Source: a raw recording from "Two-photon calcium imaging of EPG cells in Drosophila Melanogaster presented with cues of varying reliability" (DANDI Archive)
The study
The authors image EPG neurons, the head-direction (compass) cells of the Drosophila central complex, in head-fixed flies walking on an air-supported ball, with a visual stripe and/or wind as direction cues. They ask how cue reliability shapes the head-direction signal, and how cues are combined and learned.

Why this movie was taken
It is one of many recordings, not chosen for what it shows. Adult female, fly 64, 60D05/GCaMP7f (brighter when calcium rises, a proxy for activity). A bright stripe rotates in open loop, independent of the fly's turns; its speed, direction and position are not in the file. The protocerebral bridge runs across the frame; each half maps the full circle of directions. Top: two-photon fluorescence, mean of 12 planes. Bottom: same view, rise above each pixel's 20th percentile in the clip; leftover brain movement also shows there. 138 frames, 0 to 29.88 s, about 0.22 s apart, two volumes averaged per frame; depth is lost. Rotated, possibly mirrored; rigid in-plane motion correction; fixed contrast; no scale. Ball heading (cumulative degrees, each second, 0-27 s): 0 3 31 61 44 33 55 65 98 98 123 125 127 128 128 129 129 129 130 130 116 119 245 263 299 286 285 279.

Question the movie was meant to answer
Where along the bridge is EPG activity, and does its position or strength change during stripe rotation and the fly's own turning?

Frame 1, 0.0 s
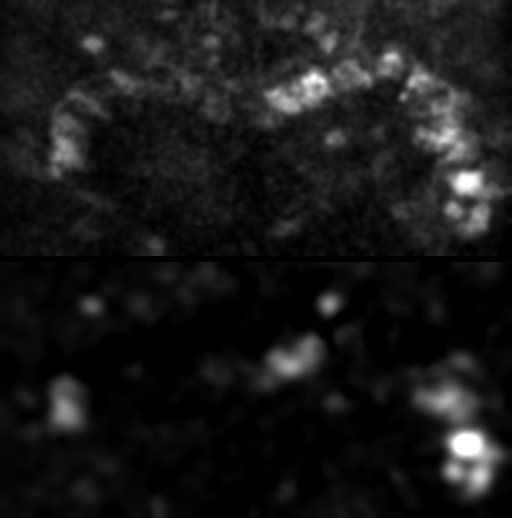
The EPG neurons form the fly's compass: they receive input in the ring-shaped ellipsoid body and send axons to glomeruli of the protocerebral bridge, the arch seen here. In other work, recurrent excitation and broad inhibition sustain one activity bump on the ring, which appears as a matching bump in each bridge half. Self-motion signals shift the bump as the fly turns, while visual input through ring neurons anchors it to cues. Here the stripe rotates regardless of the fly's turns, so the two sources can disagree; the test is whether the bump follows the stripe, the fly's turning or neither, and whether its strength changes.

The compass already holds a localized signal. GCaMP7f is raised at the outer end of the dimmer half, and in the brighter half both beside the midline and along the outer arm. I number the brighter half's glomeruli outward from this strongly lit midline pair; a fainter one lies inside it, so the pair is probably the anatomical second and third. Because each half repeats the circle, these separated sites probably represent one heading near the map's wrap-around point, rather than competing directions. The compact, very bright spot at the far outer end could be a cell body or an end glomerulus; isolated round spots off the arch are probably somata. The halves' different baseline may reflect expression or optics. The fly barely turns during the first second, but one frame cannot show what drives the bump.

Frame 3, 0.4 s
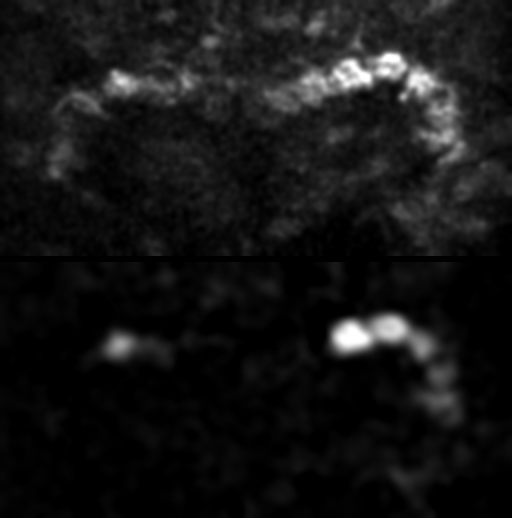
The compass has moved its bump. In the brighter half, the calcium peak leaves the glomeruli beside the midline for the next two farther out; in the dimmer half it leaves the outer end for the middle of the arm. Both therefore move the same way along the bridge, as expected if one heading on a repeated map changed. The peak had mostly moved by 0.2 s, while faint GCaMP7f signal remained at the old sites, probably residual calcium; by 0.4 s the midline pair and the dimmer half's outer end are dark and the new peaks stronger, although the brighter half's outer arm is still faintly lit.

At about 45° per glomerulus, this is a very rapid shift, yet the ball shows only 3° of net turning in the first second. Visual drive or a jump within the ring network could explain it, but stripe position is unknown. The very bright outer spot and off-arch round spots vanish together, so they were probably somata caught at a different depth in the first volume, which also makes the shift's exact size uncertain.

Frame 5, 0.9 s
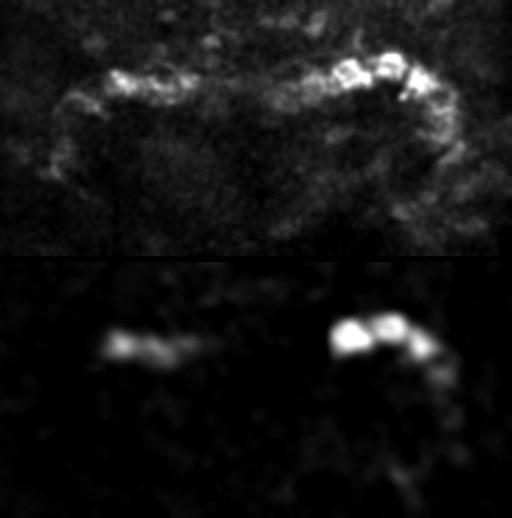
The bump has stopped jumping and is now settling, with its leading side filling in. In the brighter half, the two glomeruli lit at 0.4 s stay strong while the next one outward, at the bend, joins them by 0.7 s and remains raised. In the dimmer half, activity extends from mid-arm toward the midline. Both halves therefore recruit neighbours in the direction of the earlier shift, as one heading bump should, but the inner edge in the brighter half has not let go. The bump has broadened, moving its centre by perhaps less than one glomerulus; the changing balance among the three bright glomeruli is too small to call movement.

The end of the brighter half's outer arm fades, probably as residual calcium clears and inhibition keeps those EPG neurons quiet, while the glomerulus just past the bend brightens slightly by 0.7 s before dimming again, as the flank of a broadened bump would. With only 3° of turning in this second, self-motion alone explains little; stripe input or network settling remain possible.

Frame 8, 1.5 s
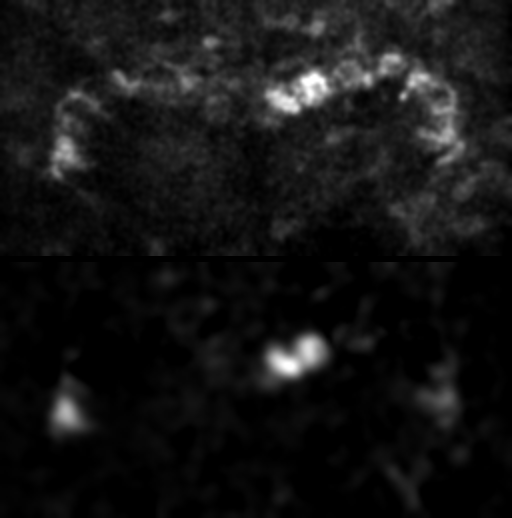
The compass has swung on to the map's wrap-around point, close to where it began at 0.0 s. By 1.1 s the three bright glomeruli weaken while outer-arm neighbours rise, the midline pair faintly appears and the dimmer half's outer end lights. At 1.3 s calcium is spread thin over old and new sites; by 1.5 s it is concentrated again in the midline pair and the dimmer half's outer end, with a weaker patch on the outer arm.

Outer-arm recruitment and the innermost glomerulus leading its neighbour favour continued travel in the same direction, perhaps nearly a full circle in 1.5 s. However, the trailing glomerulus outlasts those ahead of it, so a jump, blurred by lingering calcium, remains possible. "Settling" at 0.9 s was therefore only a brief pause. The dip in peak strength may reflect the old bump losing to the new. Ball heading changes only 28° between 1 and 2 s, too little to explain this; the rotating stripe is plausible but unconfirmed.

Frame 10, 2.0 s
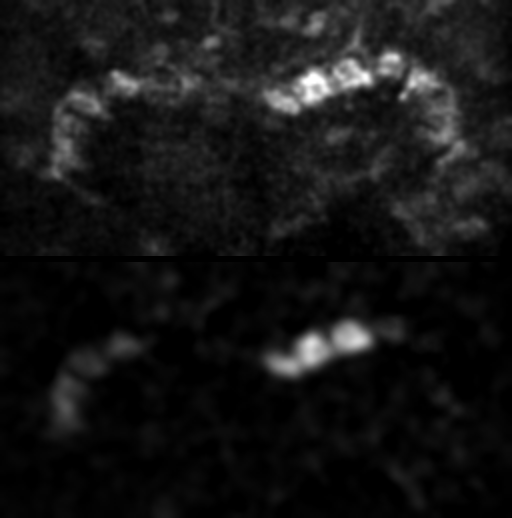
The compass bump is moving again, off the wrap-around point and along the bridge in the same direction as before 0.4 s. In the brighter half, calcium first shifts within the midline pair, with the second glomerulus overtaking the innermost at 1.7 s. By 2.0 s the third is about as strong as the second, the fourth is faintly raised and the innermost is fading. The dimmer half matches, recruiting EPG neurons from its outer end up around the bend, while the brighter half's outer arm falls nearly silent.

This neighbour-by-neighbour advance looks like travel rather than a jump, which makes travel somewhat more likely for the earlier swing too. The peak drops as activity spreads, probably because lingering calcium in trailing neurons and averaging over volumes smear a moving bump. The centre shifts by roughly one glomerulus. The fly's 28° of turning between 1 and 2 s could contribute this time, so self-motion and stripe drive cannot be separated here.

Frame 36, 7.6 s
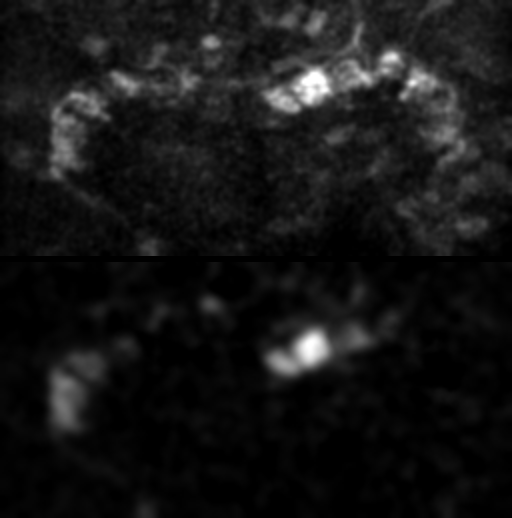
The compass is repeating its earlier sequence, as if an outside signal were pulling it round. In the brighter half, calcium leaves the midline pair at 5.7 s, dwells at the third to fifth glomeruli from 5.9 to 6.5 s, creeping outward, then returns to the midline pair by 7.2 s. By 7.6 s the third glomerulus faintly rises again. The dimmer half keeps step, from outer end to mid-arm and back. The same sequence took up 0.2 to 2.0 s, so one cycle lasts roughly 1.9 s.

The ball turns about 65° one way between 5 and 8 s, and only 10° of that between 6 and 7 s, so self-motion is far too small to carry a full lap; the rotating stripe is the likely driver, though untested. The return may not complete a lap at all. At 6.8 s the fifth glomerulus fades while the second lights before the innermost, and at 7.0 s old and new sites glow weakly together while the outer arm stays nearly dark. That order fits a step back toward the midline, or a jump, better than a forward wrap at this crossing; the dimmer half relights its end and the next site together, so it does not settle which. The bump regains full strength at each dwell.

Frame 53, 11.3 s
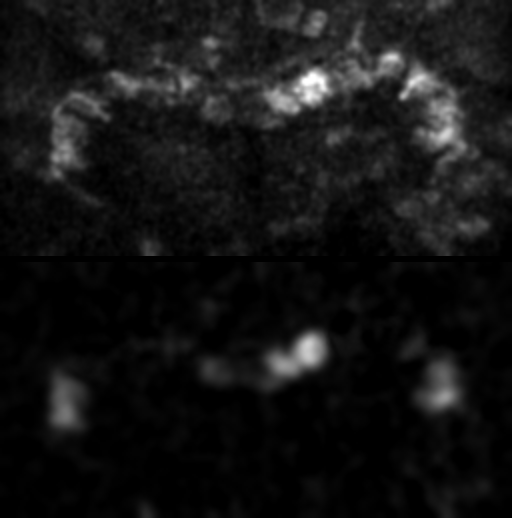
The compass still goes round about once every 1.9 s, but this lap carries the bump through EPG neurons that stayed nearly dark between 6.5 and 7.2 s. From 10.0 to 10.7 s calcium passes from the third to fifth glomeruli of the brighter half round the bend and down its outer arm, while the dimmer half's activity shifts toward the midline. By 10.9 s the dimmer half's outer end and the brighter half's innermost glomerulus light up. At 11.3 s the second glomerulus leads again, with the outer arm still raised, as expected for a bump straddling the wrap-around point.

Here, then, the wrap is a continuous relay, and the innermost glomerulus lights before the second, as forward travel predicts. The quick step is instead from midline pair to mid-arm, 9.4 to 9.8 s, with old and new sites sharing weak signal between.

The ball turns only 2° between 10 and 11 s, so self-motion cannot carry the bump this far. The rotating stripe probably does, with uneven speed perhaps reflecting uneven visual anchoring.

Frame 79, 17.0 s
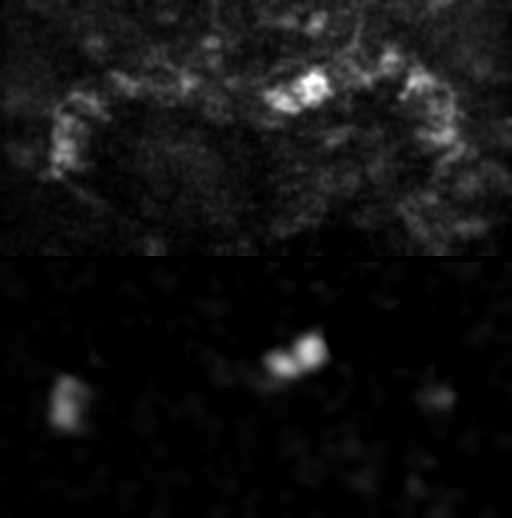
The compass keeps circling while the fly has almost stopped turning: ball heading rises only 4° from 11 to 17 s and reads the same at 15, 16 and 17 s. Yet from 15.0 to 17.0 s the EPG bump completes a lap, in the same order as before. This is the strongest evidence so far that self-motion is unnecessary for the laps. An external drive, probably the stripe through ring neurons, fits best, but without its recorded position spontaneous network rotation cannot be fully excluded.

Progress is uneven again. Calcium jumps from the midline pair to the third glomerulus by 15.5 s, lingers there and on the fourth, then by 16.1 s is thinly spread down the outer arm while the innermost glomerulus already glows. By 16.6 s the bump straddles the wrap-around point. The dimmer half keeps step.

The 5.7 s since 11.3 s fits three 1.9 s laps. The bump keeps time but weakens: averaged over a lap, the GCaMP7f rise summed across the bridge falls by about a third between 11 and 17 s. In other flies bump amplitude grows with rotational speed, partly through dopamine [PMC9729112], so near-immobility could lower it here; some round bodies off the arch also dim, so a small depth shift may contribute.

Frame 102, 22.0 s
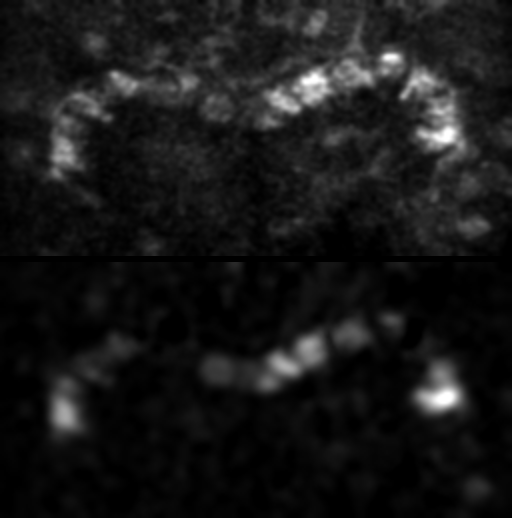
The compass keeps its usual forward lap until about 21.6 s, then seems to run backward, just as the fly makes its first large turn. From 20.1 to 20.7 s, GCaMP7f signal passes down the brighter half's outer arm to the midline pair, about 3.8 s (two laps) after its similar position at 17.0 s. It then dwells at the third to fifth glomeruli by 21.4 s.

Instead of continuing outward, by 21.8 s the fifth fades first while the second and innermost light. By 22.0 s calcium peaks at the end of the outer arm, with the midline sites still raised. The dimmer half matches, shifting from mid-arm to its outer end, with faint signal beside the midline.

Ball heading rises 126° between 21 and 22 s, so a strong self-motion signal probably overrode the visual drive. A stripe reversal or network jump remains possible, and a depth shift may exaggerate some sites. My stripe-dominated reading now needs that exception.

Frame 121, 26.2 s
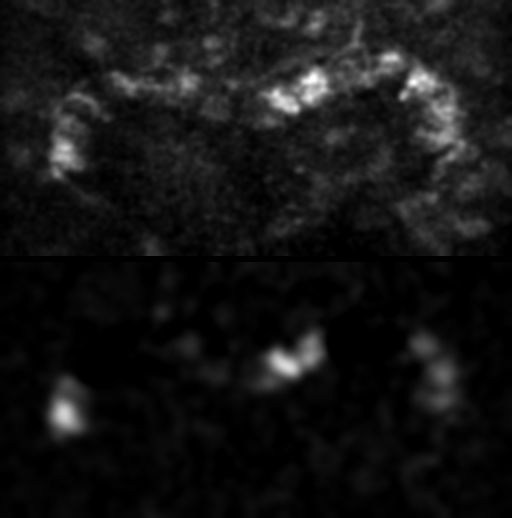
The EPG compass is back to its usual forward circling, so the disruption at 22.0 s left no obvious lasting change. From 24.2 to 24.6 s the lead passes from the innermost glomerulus of the brighter half to the second; by 25.3 s the third to fifth carry the bump. GCaMP7f signal then relays down the outer arm, while the midline pair relights from 25.7 s and dominates by 26.2 s. The dimmer half keeps step. This lap takes about 2.0 s, near the earlier 1.9 s, with strong peaks at its dwells.

Ball heading changes only about −14° from 24 to 26 s, again far too little to carry a full lap. The interval since 20.7 s, about 5.5 s, is close to three normal cycles, so the large turn probably left little lasting offset, as expected if the stripe recaptured the bump. At 24.0 s the bump reaches the wrap-around point by way of the outer arm, unlike at 22.0 s, when sites inward of the dwell lit first. The two moments end alike but are reached differently, so backward motion at the large turn remains the better reading, with a jump still possible.

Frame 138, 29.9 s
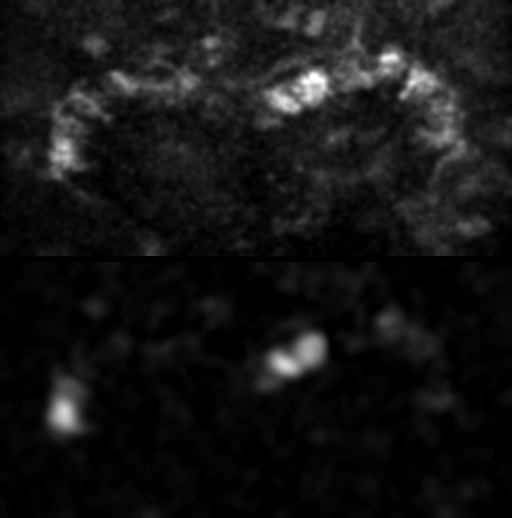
The EPG compass finishes the movie still keeping its rhythm, but the bump now seems to swing back and forth instead of going round. At 27.3 s the third to fifth glomeruli of the brighter half hold it. By 27.5 s the second lights while the innermost stays dark; at 27.7 s second and third share the peak as the fifth fades, and by 27.9 s the innermost has joined. The outer arm stays nearly silent. The dimmer half matches, sliding from mid-arm back to its outer end. From 27.9 to 28.6 s calcium advances again, from the midline pair to the third glomerulus.

By 29.2 s the third to fifth hold a strong bump, which barely moves by 29.4 s. At 29.7 s GCaMP7f signal is spread weakly over old and new sites, with the second glomerulus ahead of the innermost, and by 29.9 s the midline pair has won. Both returns fit a step back better than a forward wrap, though at the second a jump within the ring network is just as possible; competition between bumps under broad inhibition could produce either, perhaps when the visual anchor is weak.

The cycle again lasts about 2 s, consistent with stripe drive. Ball heading is missing after 27 s, so these returns cannot be compared with self-motion. Strength dips during transitions and recovers at dwells.

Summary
EPG neurons hold heading as one activity bump on a ring and project it to both halves of the bridge. From 0.2 s the bump cycled repeatedly, mostly as forward laps: in the brighter half from the midline glomeruli outward, in the dimmer half from the outer end toward the midline. Both halves kept step, as a repeated map predicts. The third glomerulus of the brighter half pulses 16 times, 1.90 s apart, with only about 0.05 s of scatter.

Travel was uneven. The bump dwelt on the third to fifth glomeruli, then usually crossed the outer arm as a relay (10.0–11.3 s). A few returns left the arm nearly dark (6.5–7.2, 27.3–27.9, 29.4–29.9 s) and look more like steps back than wraps, so not every cycle is a full lap. Cycling continued while the fly barely turned (11–19 s). Such clock-like timing points to an external driver, probably the stripe acting through ring neurons. A second recording of this fly has the same 1.90 s period and starts at nearly the same phase, although there the fly turned about 530°. A self-sustained rotation is therefore less likely, but not excluded.

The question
Partly answered. The bump's position clearly changes, alternating between the midline/outer-end pattern (1.5, 29.9 s) and mid-arm activity in both halves (for example 21.4 s). The fly's turning does not set the rhythm: it continues at 15.0–17.0 s with almost constant ball heading. The 126° turn between 21 and 22 s probably had a brief effect: the bump seems to run backward, reaching the midline pair about 0.3 s early, yet the next pulse at the third glomerulus came on time. In a closed-loop recording of another fly, turns of that sign move the bump the same backward way. Strength dips between dwells, and the whole bridge response falls by about a third from roughly 12 to 18.5 s, then recovers. Following the stripe remains unproven without its position.

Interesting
1. The bump weakens while turning nearly stops, and recovers from about 19 s. In other flies bump amplitude rises with rotational speed, partly through dopamine neurons [PMC9729112]. Sure of the dimming, unsure of the cause: some off-bridge spots also dim, so a depth shift could contribute, and this fly's second recording, without a long standstill, shows no clear relation to turning. Test: bump amplitude against total ball speed, with a calcium-independent marker.

2. The bump dwells at some headings, rushes through others, and on some cycles seems to step back instead of completing the circle. Ring-neuron input may anchor some headings more strongly; imposed cue rotation also conflicts with self-motion signals, and bumps often track it imperfectly [PMC9729112]. Fairly sure of the unevenness, less of the backward steps; the mechanism is a guess. Test: align bump phase to recorded stripe position, vary stripe speed, and silence ring neurons.

3. The rhythm survives the large turn. A full lap at this rate means about 190°/s, whereas three other flies under a rotating stripe show slow dominant bump rhythms of about 13–17 s, so stripe speed may differ between recordings. Stable visual drive could recapture the bump after a self-motion disturbance. Sure of the timing, less of recapture. Test: compare stripe speed with this rate, then stop the stripe or darken the arena and see whether cycling persists.

